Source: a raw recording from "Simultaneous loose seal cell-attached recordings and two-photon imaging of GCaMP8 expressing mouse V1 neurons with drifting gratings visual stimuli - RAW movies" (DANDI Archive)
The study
The authors test jGCaMP8 calcium sensors, delivered by AAV with a synapsin promoter, in layer 2/3 neurons of mouse primary visual cortex. Two-photon imaging is combined with a loose-seal pipette recording of one neuron's action potentials.

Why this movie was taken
It is one of many recordings collected to relate sensor fluorescence to spikes; it was not chosen for what it shows. The male mouse is lightly anaesthetized; depth about 100 µm. jGCaMP8f in cell bodies and neuropil brightens as calcium rises. Top panel: fluorescence. Bottom panel: dF/F against each pixel's 25th percentile, black -11.0% to white +57.6%. The recorded putative pyramidal neuron is about 39% from the left and 46% from the top of each panel. Full-field gratings (1 Hz, 0.05 cycles/degree), shown to the opposite eye: 270° 1.8-3.8 s, 180° 5.8-7.8, 135° 9.8-11.8, 225° 13.8-15.8, 270° 17.8-19.8, 315° 21.8-23.8, 315° 25.8-27.8, 90° 29.8-31.8. Pipette-detected single spikes: 8.4, 27.1, 28.6 s. The clip is an excerpt (0-32.79 s, 201 frames); 20 raw frames (122 Hz) are averaged per frame, about 0.16 s, blurring fast events. Pixels 0.39 µm; no motion or bleaching correction.

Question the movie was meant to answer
Does fluorescence change in the recorded neuron, other cells or neuropil, and how does any change relate in time to the spikes and gratings?

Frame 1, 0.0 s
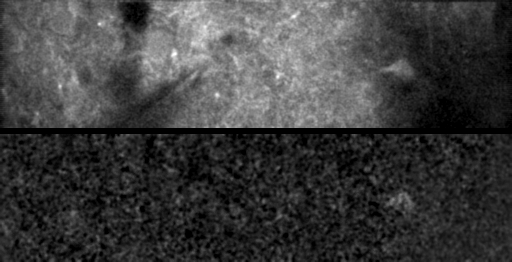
Layer 2/3 pyramidal cells and interneurons of visual cortex sit here in a dense felt of dendrites, axons and synapses, the neuropil. In neurons, an action potential opens voltage-gated calcium channels; calcium enters, binds jGCaMP8f and brightens it, then is buffered and pumped out. Because synaptic input and passing axons also raise calcium, neuropil can brighten while a given soma stays silent. Gratings of different directions will test which cells and processes are driven, and the loose-seal pipette will show whether the recorded neuron's rare single spikes leave a visible somatic signal. In other work a single spike's jGCaMP8f transient lasts only a few hundred milliseconds or less, so each may fill just one or two of these averaged frames.

No grating is on yet and the pipette has detected no spike, and the tissue is close to rest: neuropil fluorescence is diffuse, with almost no coherent dF/F, including around the recorded neuron. The oblique dark track ending beside that neuron is probably the unlabelled pipette, and the dark round gap probably a blood vessel. One exception is a tapered soma far from the recorded cell, in the shadowed tissue, whose dF/F is modestly raised. It may be spontaneously active or decaying from earlier firing, though slight tissue movement could also contribute.

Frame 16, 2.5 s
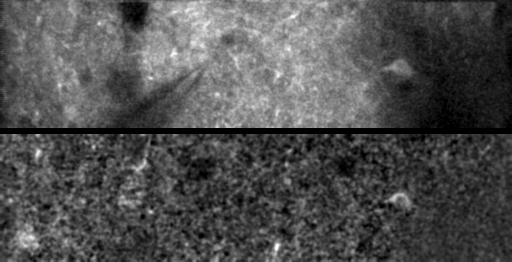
A patch about the size of a cell body, beyond the vessel near the edge of the field, has raised its calcium. It is already clear at 1.6 s, just before the 270° grating begins, and is still bright 0.7 s into it. The grating therefore did not start this rise, though it may help sustain it. Repeated spontaneous firing probably keeps jGCaMP8f calcium-bound, since a single spike's signal should have faded by now.

The wider neuropil is starting to brighten too. Mean dF/F beyond the vessel, near 4% at 2.0 s, climbs from 2.3 s to about 10% at 2.5 s, with a smaller rise elsewhere. A 0.5-0.7 s lag allows visual drive, but a 6% rise at 0.3-0.8 s came with no grating. Isolated puncta and a short process also brighten, probably boutons or dendritic segments receiving input. The recorded neuron stays dim, consistent with its lack of detected spikes.

At 1.3 s the tissue jumps by nearly 1 µm, then recovers. A much weaker shift probably explains the rim-shaped signal on the tapered soma now, so it is not good evidence of firing.

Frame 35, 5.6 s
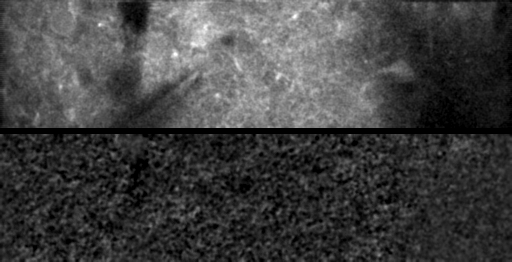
The neuropil's calcium rises through the 270° grating and falls back soon after it ends. Beyond the vessel mean dF/F climbs to about 18% at 3.0 s, stays near 15-18% until 4.1 s and is down to 2% by 4.6 s; the tissue on the other side follows at about 12%. Many axons and dendrites were probably active together. A start about 0.5 s after onset and an end within 0.8 s of offset suit visual drive, and in other V1 recordings light anaesthesia strengthens neuropil responses to gratings (PMC5519560). One presentation cannot exclude spontaneous network activity, since a weaker rise at 4.9-5.2 s comes with no grating.

The first soma-sized patch has largely faded by 3.0 s while the neuropil is still high, so the grating did not sustain its calcium. Another soma-sized patch beyond the vessel flares at 4.4 s, after offset, and dims by 4.6 s. One small spot, probably a bouton or dendritic segment, lights at 2.5-2.8 s and again at 4.6 s, and a compact structure flares at 3.8-3.9 s.

The recorded neuron's soma rises only with, and less than, the neuropil around it, matching its silence. By 5.6 s the tissue is quiet.

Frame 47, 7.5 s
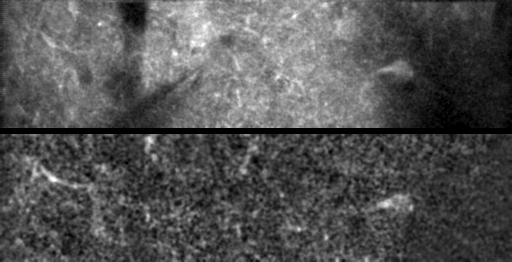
Calcium rises abruptly in a scattered set of processes late in the 180° grating. The neuropil stays at rest through 7.4 s, 1.6 s into the stimulus; by 7.5 s a long, branched process beyond the vessel from the pipette is bright, along with short segments elsewhere and a diffuse signal of about 10%. Signal along the branch, not just at spots, suggests a dendrite carrying back-propagating spikes or a dendritic event, or an axon firing.

The tapered soma and its proximal process brighten together across most of the cell, which fits firing better than its earlier rim-shaped signal. The tissue is not displaced at this moment, so the fine processes that appear together in raw fluorescence are more likely filling with calcium than moving into view. The long delay after onset makes direct visual drive uncertain; a spontaneous network event is equally plausible.

The recorded neuron shows no distinct somatic rise, 0.9 s before its first detected spike.

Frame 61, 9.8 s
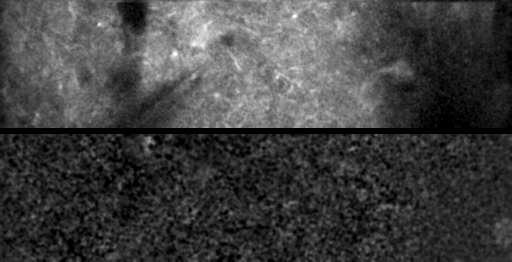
The network event in the neuropil broadens just as the 180° grating ends, then collapses. At 7.9 s the long process has broken into bright segments, while puncta and diffuse dF/F rise across the tissue, strongest beyond the vessel at about 15%. By 8.4 s half of this has gone and by 8.7 s the tissue is near rest, as expected if calcium is quickly cleared. A response to grating offset is possible, but a second rise of similar size, again tissue-wide, peaks at 9.2 s with no grating and is over by 9.7 s, so spontaneous bursts plainly occur. The tapered soma is back at baseline by 7.9 s, after brief firing.

The recorded neuron shows no distinct somatic rise at 8.4 or 8.5 s, around its first detected spike: its fluorescence falls with the collapsing neuropil, which could hide a small transient. A tiny spot in the shadowed tissue flares at 8.4 s, perhaps a bouton.

A soma-sized patch at the edge of the shadowed tissue, farthest from the pipette, brightens at 7.9-8.5 s and again from 9.5 s, before the 135° grating. It is a different cell from the patch beyond the vessel and is probably firing spontaneously. The lasting signal beside the vessel more likely reflects slight displacement.

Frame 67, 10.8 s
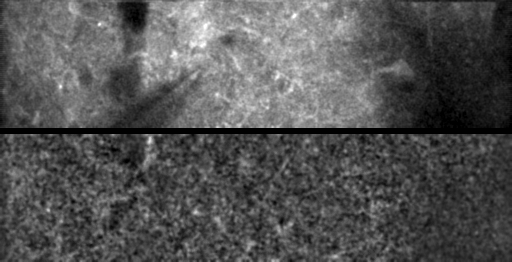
Several separate elements raise calcium one after another in the first second of the 135° grating, before a diffuse neuropil rise. At 10.0 s a long, thin process passing close to the recorded neuron lights along its length and is gone by 10.2 s, as expected if one or a few spikes swept along an axon or dendrite. The soma-sized cell at the edge of the shadowed tissue peaks then too and is faint by 10.5 s; it began before the grating.

On the opposite side, beyond the vessel, a soma-sized patch is raised from 10.2 to 10.7 s, at the site that flared at 4.4 s, probably a cell firing repeatedly. At 10.5 s branches and puncta flare between the recorded neuron and the tapered soma, most fading within a frame.

By 10.7-10.8 s dF/F is up across the neuropil, to about 8-9%. Its lag of 0.7-0.9 s is close to the first 270° response and much shorter than the 180° one, which leaves visual drive possible but unproven; the stronger vessel-edge signal probably reflects slight displacement. The recorded neuron shows no distinct somatic rise, matching its silence.

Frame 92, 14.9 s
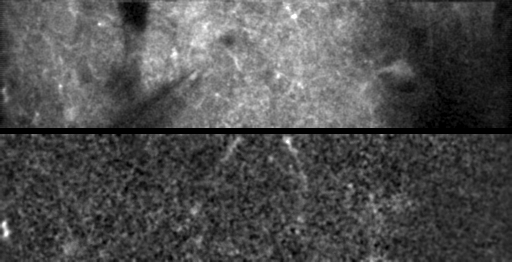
The neuropil stays active through the rest of the 135° grating, at 9-14% beyond the vessel until 11.8 s, then falls to rest by 12.5 s. That fits sensory drive, but spontaneous activity does much the same: a new rise starts at 13.0 s, before the 225° grating, and holds at 7-11% across the grating's onset until 14.8 s with no clear step.

During that spontaneous rise a soma-sized patch near the tapered soma brightens from 13.3 s, peaks at 13.4 s with short processes and puncta around it, and fades by 14.1 s. A spot with an attached process in the shadowed tissue flares at 13.6 s. Probably a neuron fired several times together with nearby boutons or dendrites, and calcium was then cleared.

During the 225° grating, a compact structure at the field edge beyond the vessel brightens at 14.3 s and again at 14.9 s. Two thin processes light at 14.8-14.9 s, one extending from a bright spot, probably dendrites or axons carrying spikes, while the diffuse signal is falling.

The recorded neuron shows no distinct somatic rise, matching its silence.

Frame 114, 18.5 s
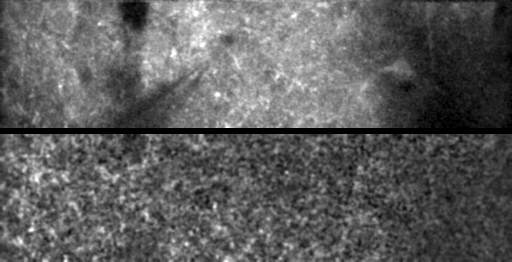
The neuropil's calcium rises diffusely twice, during separate gratings, with brief activity in single cells and processes between them. The first rise runs from 15.2 to 15.7 s, late in the 225° grating, and the tissue is at rest by 16.1 s.

With no grating on, a compact spot beyond the vessel flares at 16.7 s, probably a bouton or dendritic segment. From 17.1 to 17.5 s a soma-sized patch with a short process brightens just beside the recorded neuron, and a long thin process lights at 17.1 and 17.4 s as if running from it toward the tapered soma. The pipette detected no spike, so this is probably a neighbouring neuron firing repeatedly, the process being its dendrite or axon. All have faded by 17.9 s.

The second rise, strongest beyond the vessel, starts by 18.0-18.2 s, within 0.4 s of the 270° onset, and is at 17% by 18.5 s. The first 270° grating also raised the neuropil to this level, somewhat more slowly. Repetition for the same direction makes visual drive more plausible, though spontaneous bursts of lower amplitude continue between gratings. The recorded neuron shows no distinct somatic rise, matching its silence.

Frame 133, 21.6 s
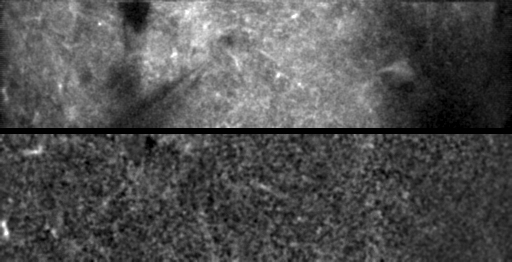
The neuropil's calcium stays high for the whole 270° grating: beyond the vessel dF/F remains at 13-18% and reaches 21% at 19.8 s, then drops to 6% by 20.2 s, within half a second of offset. This matches the sustained course of the first 270° grating and favours visual drive of many axons and dendrites. A second rise to about 14% at 20.7-21.1 s has no grating, so network activity also recurs spontaneously.

Single elements stand out above this. At 19.0 s two thin processes near the recorded neuron light along their lengths, and the field-edge structure flares from 18.9 to 19.5 s. The strongest event comes at 19.8-20.0 s, as the grating ends: two processes converge beside the vessel on a round, soma-sized patch, all bright, followed at 20.0 s by a compact patch beside the pipette shaft. The same processes and patch light again at 20.7-20.8 s, so they are probably one neuron firing in two bouts.

A long process in the shadowed tissue lights at 19.5-19.7 s and again at 20.7 s, with a faint soma-sized patch near its end, probably another neuron. At 21.5 s several thin processes and the field-edge structure flare as the neuropil declines. The recorded neuron shows no distinct somatic rise, matching its silence.

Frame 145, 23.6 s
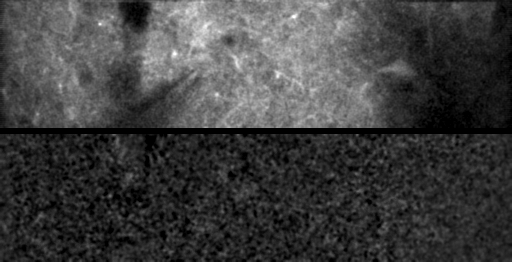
Calcium rises first in scattered processes and then diffusely through the neuropil during the 315° grating. The tissue is near rest at 22.0 s. By 22.3 s, 0.5 s after onset, the long thin process in the shadowed tissue lights with a compact spot and several short segments, probably dendrites, axons or boutons carrying spikes. A soma-sized patch beside the tapered soma rises too, with the long process and an oblique one pointing to it, and is faintly visible until 23.1 s, after the processes have faded. The long process and patch also lit together at 19.5 and 20.7 s, so they probably belong to one slightly out-of-focus neuron whose soma clears calcium more slowly than its fine processes.

The diffuse rise peaks at about 12% at 22.6 s, strongest beyond the vessel, has mostly subsided by 23.0 s and is at rest by 23.3 s with the grating still on. Its lag of 0.7-0.8 s allows visual drive, but it is smaller and briefer than either 270° response, so 315° either drives this patch of neuropil weakly or merely coincided with a spontaneous burst. The recorded neuron shows no distinct somatic rise, matching its silence.

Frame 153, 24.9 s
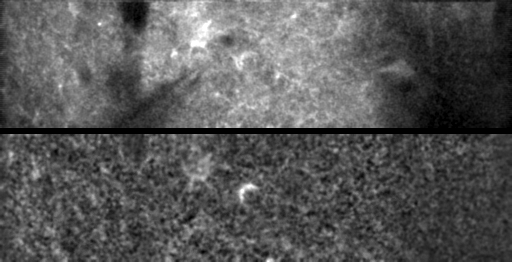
A neuron beside the recorded cell probably fires spontaneously. The tissue stays quiet through the end of the 315° grating at 23.8 s and until 24.6 s, arguing against a consistent offset response. By 24.8 s a soma-sized patch bordering the recorded neuron is bright, with a process running from it past the pipette tip. A long thin process toward the tapered soma also lights. The same patch and long process lit together at 17.1-17.5 s, so the process is probably this neuron's own dendrite or axon. Calcium in the fine processes has largely faded at 24.9 s while the patch persists, perhaps because thin processes clear calcium faster.

At 24.9 s a crescent lights nearby, probably a curved process or the cytoplasmic rim of another active cell. The neuropil also rises diffusely to about 11%. With no grating on, this shows that such rises need no concurrent stimulus.

The pipette detects no spike, so the adjacent signal is probably not the recorded neuron's, although blurred light could spill into it.

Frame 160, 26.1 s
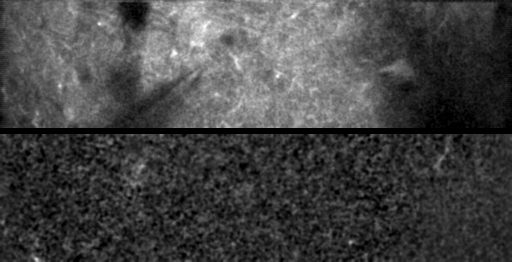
The spontaneous network event winds down before the 315° grating, with different elements clearing at different times. Calcium in the soma-sized patch bordering the recorded neuron fades to a trace by 25.1 s. The crescent stays high until then, weakens at 25.2 s and is gone by 25.6 s. Outlasting one expected single-spike transient, it probably reflects repeated firing.

Diffuse neuropil calcium, again strongest beyond the vessel, holds at 10-13% through 25.6 s, when several short segments there also brighten. A compact spot flares at 25.7 s, probably a bouton or dendritic segment, and by 25.9 s the tissue is at rest. Because this rise ends as the grating begins at 25.8 s, it was not visually driven.

At 26.1 s, 0.3 s into the grating, only a thin process in the shadowed tissue, a small spot at the field margin beyond the vessel and a faint patch by the vessel are raised; displacement could explain the last. The recorded neuron shows no distinct somatic rise, matching its silence.

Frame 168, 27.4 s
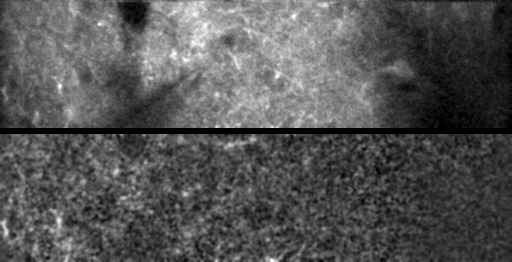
Separate cells and processes raise calcium in sequence during the second 315° grating, after quiet through 26.2 s. Diffuse neuropil calcium rises modestly, to about 7%, at 26.4-26.6 s, 0.6-0.8 s after onset. At 26.6 s the crescent near the recorded neuron that lit at 24.9 s flares again and has nearly faded one frame later, fitting a brief spike or dendritic event. The compact field-edge structure beyond the vessel, which also flared at 14.9, 19.0 and 21.6 s, peaks at 26.7-26.9 s and is still raised at 27.4 s, suggesting repeated firing. A rounded, soma-like patch in the shadowed tissue stays faintly raised until 26.9 s.

Neuropil calcium climbs again from 27.1 s, reaching about 13% beyond the vessel at 27.4 s. The first rise matches the earlier 315° lag, modestly favouring visual drive, though spontaneous activity remains possible.

The recorded soma rises by about 5% in the frame of its 27.1 s spike and holds at 27.2 s, but the surrounding neuropil rises almost as much at the same moment. A spike signal may be present, yet it cannot be separated from that shared rise. A faint spot beside the soma at 27.4 s is no stronger than others elsewhere.

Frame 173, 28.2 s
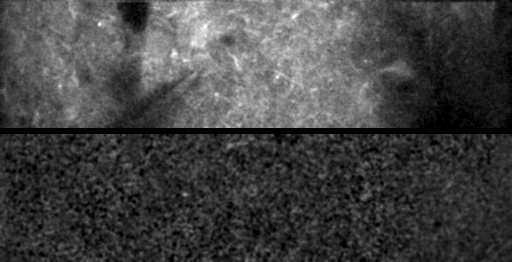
The neuropil's second calcium rise of this 315° grating peaks beyond the vessel at 27.5 s, with several compact segments still bright there. It is mostly gone by 27.7 s and near rest by 27.9 s. The decline begins before the grating ends at 27.8 s, so stimulus offset did not trigger it; synchronous input probably stopped and calcium was cleared. This peak follows the 26.6 s rise by about 0.9 s, close to the grating's one-second cycle. Cycle-locked drive is possible, but two rises cannot exclude spontaneous bursts.

At 28.0 s, with no grating, a spot beside the recorded neuron, an elongated segment at the nearby field edge and small spots toward the tapered soma brighten, then weaken by 28.2 s. These are probably boutons or dendritic segments receiving or carrying brief activity. The spot beside the recorded neuron returns without a spike, further weakening any link between its 27.4 s signal and the 27.1 s spike. The recorded soma shows no distinct rise.

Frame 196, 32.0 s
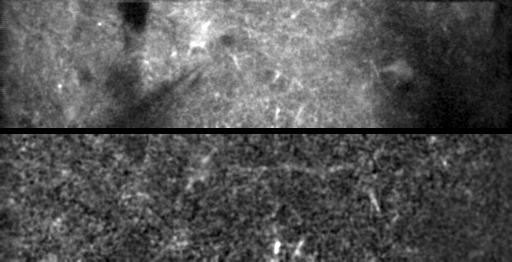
The recorded neuron's third spike, at 28.6 s, probably leaves a small somatic calcium signal. In otherwise quiet tissue its soma brightens by about 7% in the frame containing the spike, stays up in the next and is back at baseline by 28.9 s, while the surrounding neuropil flickers by less and is at rest one frame sooner. This is the soma's largest excess over its surroundings so far, and it is centred on the cell; jGCaMP8f decays within tens of milliseconds after one spike in boutons (PMC12045362), so averaging shrinks it.

The 90° grating evokes little. At 29.7 s, just before it, a ring-shaped soma at the edge of the shadowed tissue, the cell last active at 10.0 s, brightens with processes around the tapered soma; it fades by 30.5 s. The neuropil rise, also begun by 29.7 s, peaks near 9% at 30.0 s and is over by 30.3 s with the grating still on.

At 32.0 s, just after offset, two short segments and a process beside the tapered soma flare. The neuron bordering the recorded cell also lights as an arch, with the same long process as at 17.4 and 24.8 s. No spike was detected, so it is again the neighbour. The neuropil is rising, to about 10%.

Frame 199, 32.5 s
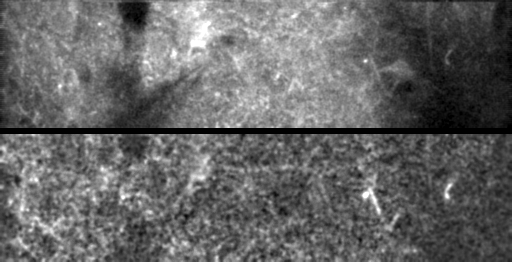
The tissue enters a large network event with no grating on. Neuropil calcium beyond the vessel doubles from about 10% at 32.0 s to 21% at 32.5 s, as high as at any time in the movie, with a smaller rise elsewhere and a branched process standing out at 32.5 s. The rise began about 0.2 s after the 90° grating ended; earlier gratings gave no consistent offset response, so spontaneous synchrony is more likely.

Single elements follow their own time courses. The two short segments that flared at 32.0 s weaken by 32.1 s and are gone by 32.3 s, fitting brief dendritic or axonal activity. The process beside the tapered soma instead stays raised and strengthens through 32.5 s, so it may be firing repeatedly. A compact spot next to it and a curved segment in the shadowed tissue light at 32.5 s, probably boutons or dendritic segments.

The arch bordering the recorded neuron stays bright through 32.5 s, and the long process running from it remains faintly raised. This is the neighbouring neuron, probably firing repeatedly, since the pipette detects no spike and the tissue is not displaced. The recorded soma rises less than its surroundings, with no distinct signal of its own.

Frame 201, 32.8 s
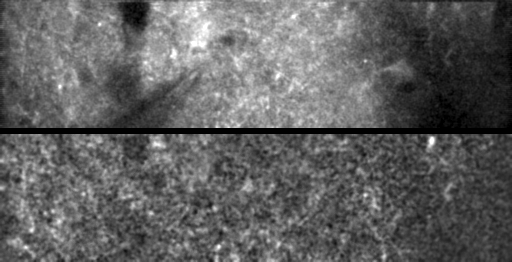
The network event has begun to subside but is still strong as the clip ends, with calcium clearing at different rates in different compartments. The branched process beyond the vessel is no longer distinct at 32.6 s, although diffuse neuropil calcium there only eases from about 21% to 18% by 32.8 s. The process beside the tapered soma stays high through 32.6 s, then dims sharply; its neighbouring spot and the curved segment decline more steadily. The longer signal fits repeated firing.

A compact spot in the shadowed tissue at the field edge flares at 32.8 s, perhaps a bouton or dendritic segment; a patch beside the vessel could be slight displacement.

The arch of the neighbouring neuron fades after 32.5 s, and the recorded soma shows no rise beyond the shared neuropil signal. Across the clip, only the recorded neuron's 28.6 s spike, fired in quiet tissue, left a separable somatic signal; the 27.1 s spike coincided with a neuropil rise and the 8.4 s spike with a fall. The neuropil rose for the length of both 270° gratings but also without any grating, so visual drive is likely for that direction and unproven for the rest.

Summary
Layer 2/3 neurons and their neuropil raise calcium when action potentials or synaptic input open calcium channels; jGCaMP8f brightens, then dims as calcium is buffered and pumped out. Over this movie the tissue alternated between rest and partly synchronous activity. Neuropil rises, strongest beyond the vessel, lasted through both 270° gratings (2.3-4.3, 18.0-20.0 s) and much of the 135° grating (10.7-12.0 s). Others were shorter, spanned a grating's start or end, or came with no grating (7.5-8.4, 9.0-9.3, 13.1-14.8, 15.2-15.7, 20.5-21.5, 22.5-22.8, 24.9-25.7, 27.1-27.7, 29.7-30.2, 32.0-32.8 s). Single cells fired at their own times: beyond the vessel (1.6-2.5, 4.4, 10.2-10.7 s), at the edge of the shadowed tissue (8.0, 9.5-10.3, 29.7-30.3 s), beside the vessel (19.8, 20.8 s) and beside the recorded cell (17.1-17.5, 24.8-25.1, 32.0-32.5 s). Most signals faded within a few frames, fitting fast calcium clearance. Only one clear tissue jump occurred, at 1.3 s.

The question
The movie answers it partly. Fluorescence clearly changes in neuropil, single processes and other cells. The recorded soma mostly follows its neuropil at lower amplitude. After the 28.6 s spike it brightens by about 7% for two frames in quiet tissue, its largest excess over its surroundings in the clip, so this single spike probably left a visible signal. At 27.1 s it rises with the neuropil and cannot be separated; at 8.4 s nothing is seen as the neuropil falls. With 0.16 s averaging, small transients are easily missed. Both 270° gratings gave the longest and among the highest neuropil signals (about 16% beyond the vessel against a clip mean of 6%), starting 0.2-0.7 s after onset and ending within about 0.8 s of offset, which favours visual drive. The two 315° gratings gave only brief rises, 180° a late one and 90° one that began before the stimulus. Similar rises without gratings (9.2, 24.9, 32.5 s) and so few repeats leave direction tuning unproven.

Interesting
1. Neuropil rises are strongest beyond the vessel, and 270° sustains them while 315° does not. Local axons there may share direction-selective input, or its dimmer baseline may inflate dF/F. In other work neuropil patches in V1 respond to gratings more reliably than single cells (PMC5519560). Confidence: moderate for the pattern, low for the cause. Test with many grating and blank trials, a calcium-insensitive second fluorophore, and local field potential.

2. A neuron bordering the recorded cell lights three times (17.4, 24.8, 32.0 s), each time with the same long thin process, whose signal has largely faded by 24.9 s while the soma stays bright. The process is probably its own dendrite or axon, clearing calcium faster because of its high surface-to-volume ratio. None of these bouts coincides with a grating or a recorded spike. Confidence: moderate for the pairing, low to moderate for the mechanism. Test by full-rate imaging of soma and process in one filled cell.

3. A compact structure at the field edge beyond the vessel flares repeatedly (14.3-14.9, 18.9-19.5, 21.5, 26.7-27.4 s), with and without gratings. With the tissue steady at these times, it is more likely an active dendrite, bouton or cell fragment at the field edge than one moving into focus. Confidence: moderate to high that it recurs, low on identity. Test with a wider field and sparse structural labelling.

